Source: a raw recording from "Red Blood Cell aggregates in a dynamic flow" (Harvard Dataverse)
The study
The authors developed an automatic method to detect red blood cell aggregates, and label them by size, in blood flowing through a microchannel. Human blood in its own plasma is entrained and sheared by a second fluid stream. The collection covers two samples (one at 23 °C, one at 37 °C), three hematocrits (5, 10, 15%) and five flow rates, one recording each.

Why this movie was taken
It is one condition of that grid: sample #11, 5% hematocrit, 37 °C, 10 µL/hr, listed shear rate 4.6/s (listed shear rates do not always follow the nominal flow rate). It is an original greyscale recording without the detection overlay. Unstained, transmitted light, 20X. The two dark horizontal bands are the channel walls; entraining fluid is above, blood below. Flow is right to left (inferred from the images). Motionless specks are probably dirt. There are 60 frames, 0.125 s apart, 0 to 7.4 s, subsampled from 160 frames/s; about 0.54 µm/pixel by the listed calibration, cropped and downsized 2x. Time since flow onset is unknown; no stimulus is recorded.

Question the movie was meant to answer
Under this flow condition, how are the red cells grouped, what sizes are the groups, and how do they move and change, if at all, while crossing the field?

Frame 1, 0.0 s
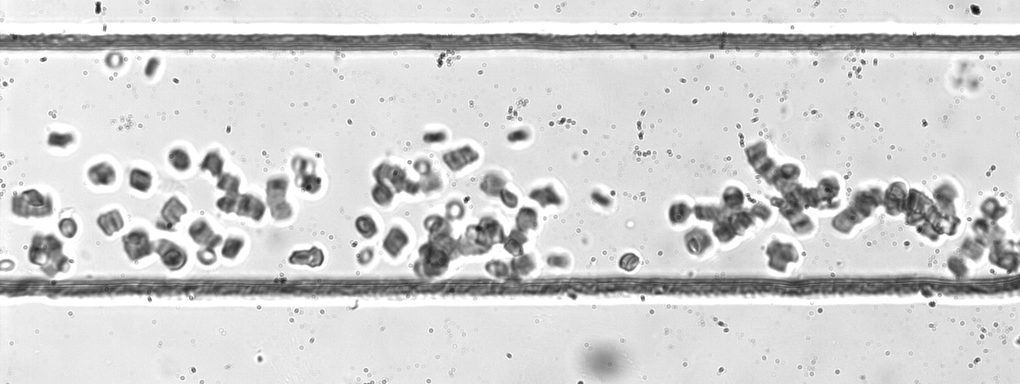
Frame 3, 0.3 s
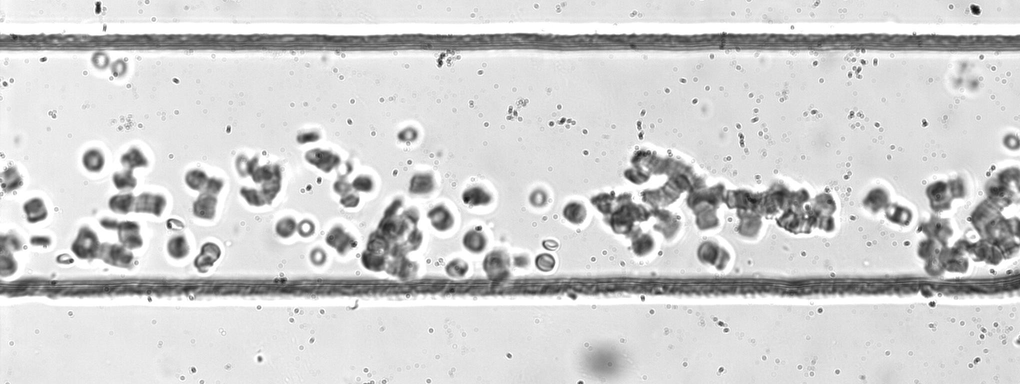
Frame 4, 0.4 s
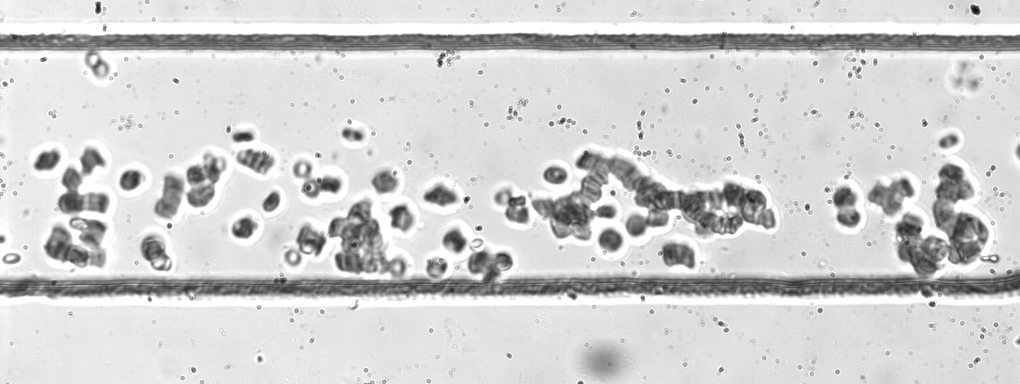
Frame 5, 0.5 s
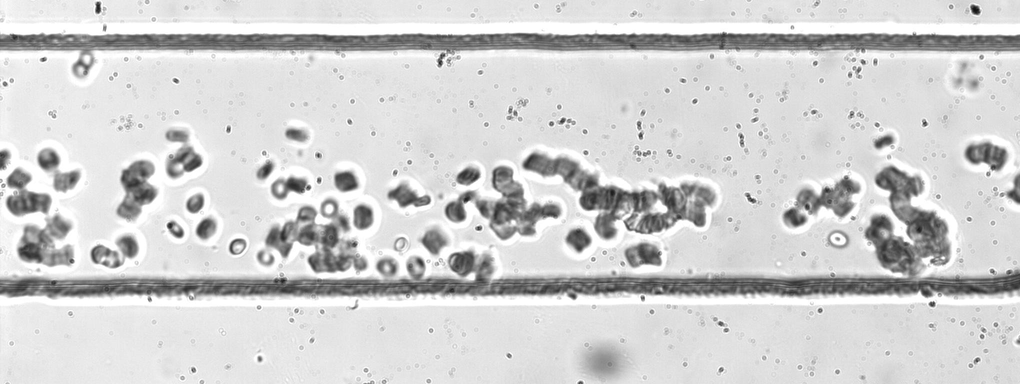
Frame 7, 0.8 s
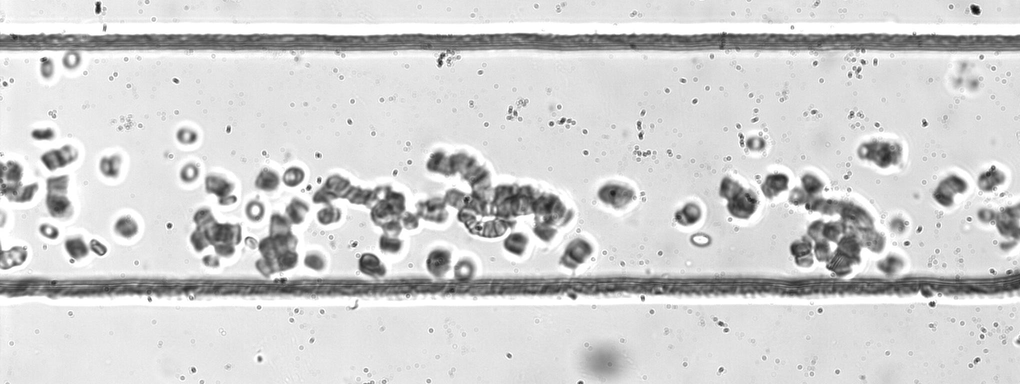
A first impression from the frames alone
Red cells fall into two optical and speed classes, suggesting that aggregates are layered in depth, perhaps by settling. Most groups share a similar soft, dark appearance with a bright halo and move slowly. A minority, mostly single cells, have crisp outlines or inverted, bright-centred contrast and often run about twice as fast at a similar distance from the side wall (for example about 210-265 against 70-130 µm/s at 2.5-3.6 s, and about 665 against 260-390 at 7.4 s). The notes treat depth only as a source of false overlaps. The shared defocus of nearly all large groups suggests that they occupy a preferred depth away from mid-plane. Aggregates are known to settle faster than single cells, so settling toward the floor is a plausible cause. If so, the aggregates experience a different shear from the one assigned to the channel, and size may be sorted by depth. A sharply outlined rouleau at 5.4-6.0 s shows that the sorting is incomplete.

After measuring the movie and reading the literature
Sharp cells outrun blurred cells, hinting at depth layers
In slow blood flow through a tiny channel, sharply focused red cells move about twice as fast as blurred cells and clumps at the same distance from the side wall, most likely because the blurred majority travels closer to the channel's floor or roof; why it is there was not tested.

Untested first. Nothing here measures depth. There is no focal stack, defocus calibration, inverted chip or density-matched control, so depth layering is inferred and settling is a hypothesis.

What is seen. In the main movie 23 of 23 crisp tracks run faster than 1.4 times the local flow, against 5 of 87 soft, haloed tracks. Of the 22 crisp tracks with a soft neighbour at the same height and time, all 22 outran every such neighbour, without any flow reference. Normalising by local flow matters, because the flow slows from 59 to 20 and rises to 76 px/frame. The result repeats in three of four other recordings (10 of 14, 22 of 25 and 9 of 14 crisp tracks fast; 0 of 63, 1 of 59 and 1 of 22 soft); the fastest flow could not be tracked.

What went against the reader's wording. The classes are ends of a continuum: sharpness predicts speed among slow objects too (partial r 0.71). Five of 53 crisp tracks in the other movies are slow, all close to the side wall. Size is a weak part of the story. Fast tracks are richer in single cells (34 of 50 against 87 of 255 over four movies), significantly in two movies, but tracking favours fast singles; 28 of 87 soft tracks in the main movie are single-sized, and area does not predict speed at fixed wall distance. One sharp rouleau moved at 109-112 px/frame where the local flow was mostly about 42.

What it probably means. In a channel 60 µm deep imaged with a 4 µm depth of field (companion paper), objects in focus near the fast core will outrun defocused ones near a horizontal wall. A duct profile puts the soft objects about 5-7 µm from floor or roof, if the channel is the published one and crisp cells move at peak speed. That they lie on one side rests on only 8 low-halo tracks, none slow. Settling upstream or dense plasma slumping under saline would both bring single cells and groups down; they are not separable here.

Could the recording create it? The image is a projection through depth, so overlaps can break or merge objects and bias sizes; the eight-frames-per-second subsampling loses fast objects. Shuffled frames give few or no false tracks, and motion blur would make fast cells softer, the opposite of what is seen.

Literature. PMC6053157, opened, admits aggregates in different planes but uses mid-plane shear. Settling of red cell aggregates is known. What is left is the measured sharpness-speed coupling and a warning about assigned shear. The linked 2017 paper was not available.

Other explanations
1. Denser plasma slumping under the lighter saline, carrying single cells and groups to the floor together. For: soft single cells also far into the saline side. Not tested; about 0.25, possibly together with settling.
2. Cells near both floor and roof. Against: one shared soft appearance, no slow low-halo track, but only 8 low-halo tracks and no defocus calibration. About 0.25.
3. Groups slow because they are large. Against: partial area-speed r -0.12 to 0.04 in four movies; soft singles no faster than soft groups; one sharp fast rouleau. About 0.03.
4. Tracking or unsteady-flow confound. Against: shuffled and reversed controls and matching in time and height without a flow reference. About 0.02.
5. Edge-on orientation making cells look crisp. Adds noise, does not predict speed; the trend also holds within groups (Spearman 0.74 main, but 0.19, n=13, not significant in Q20). About 0.03.

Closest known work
Nearest: PMC6053157 (opened). Same: device type, sample number, aggregates in different planes. Differs: no depth, focus or speed comparison; mid-plane shear. Left as new: the measured sharpness-speed coupling and its independence of size.
PMC9670059 (opened). Same: red cell aggregates sediment, largest leave first, single cells stay above. Differs: settling suspension in dextran, no channel flow.
PMC9229591 (opened). Same: cells settle in a horizontal driving syringe and change what enters a co-flow channel. Differs: bulk intensity, no single objects.
PMC3447936 (abstract only): red-cell velocimetry underestimates flow by up to 50% in vivo; related bias, other setting.
PMC7026440 (abstract only): holographic depth tracking of settling red cells; the measurement missing here.

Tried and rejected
Raw speeds pooled over the movie: flow varies about 4-fold. Three-frame crisp chains in other movies: up to 20 shuffled against 98 real, so four-frame chains were used. Specks as depth reference: fixed to camera or optics, not the chip; same rows while walls shift 7-44 px. Wall-edge gradient as focus reference: 0.26-0.29 in four movies, uninformative. Q35: inconclusive. Earlier wording 'no sharp object is slow' was too wide: 5 of 53 crisp tracks in other movies are slow near the side wall. Singles among fast tracks: odds 2.5 main (p=0.11), 6.9 Q5 (0.002), 5.0 Q7.5 (0.02), 4.6 Q20 (0.36). The sharp rouleau match at frames 47-48 jumped to another object and was dropped.

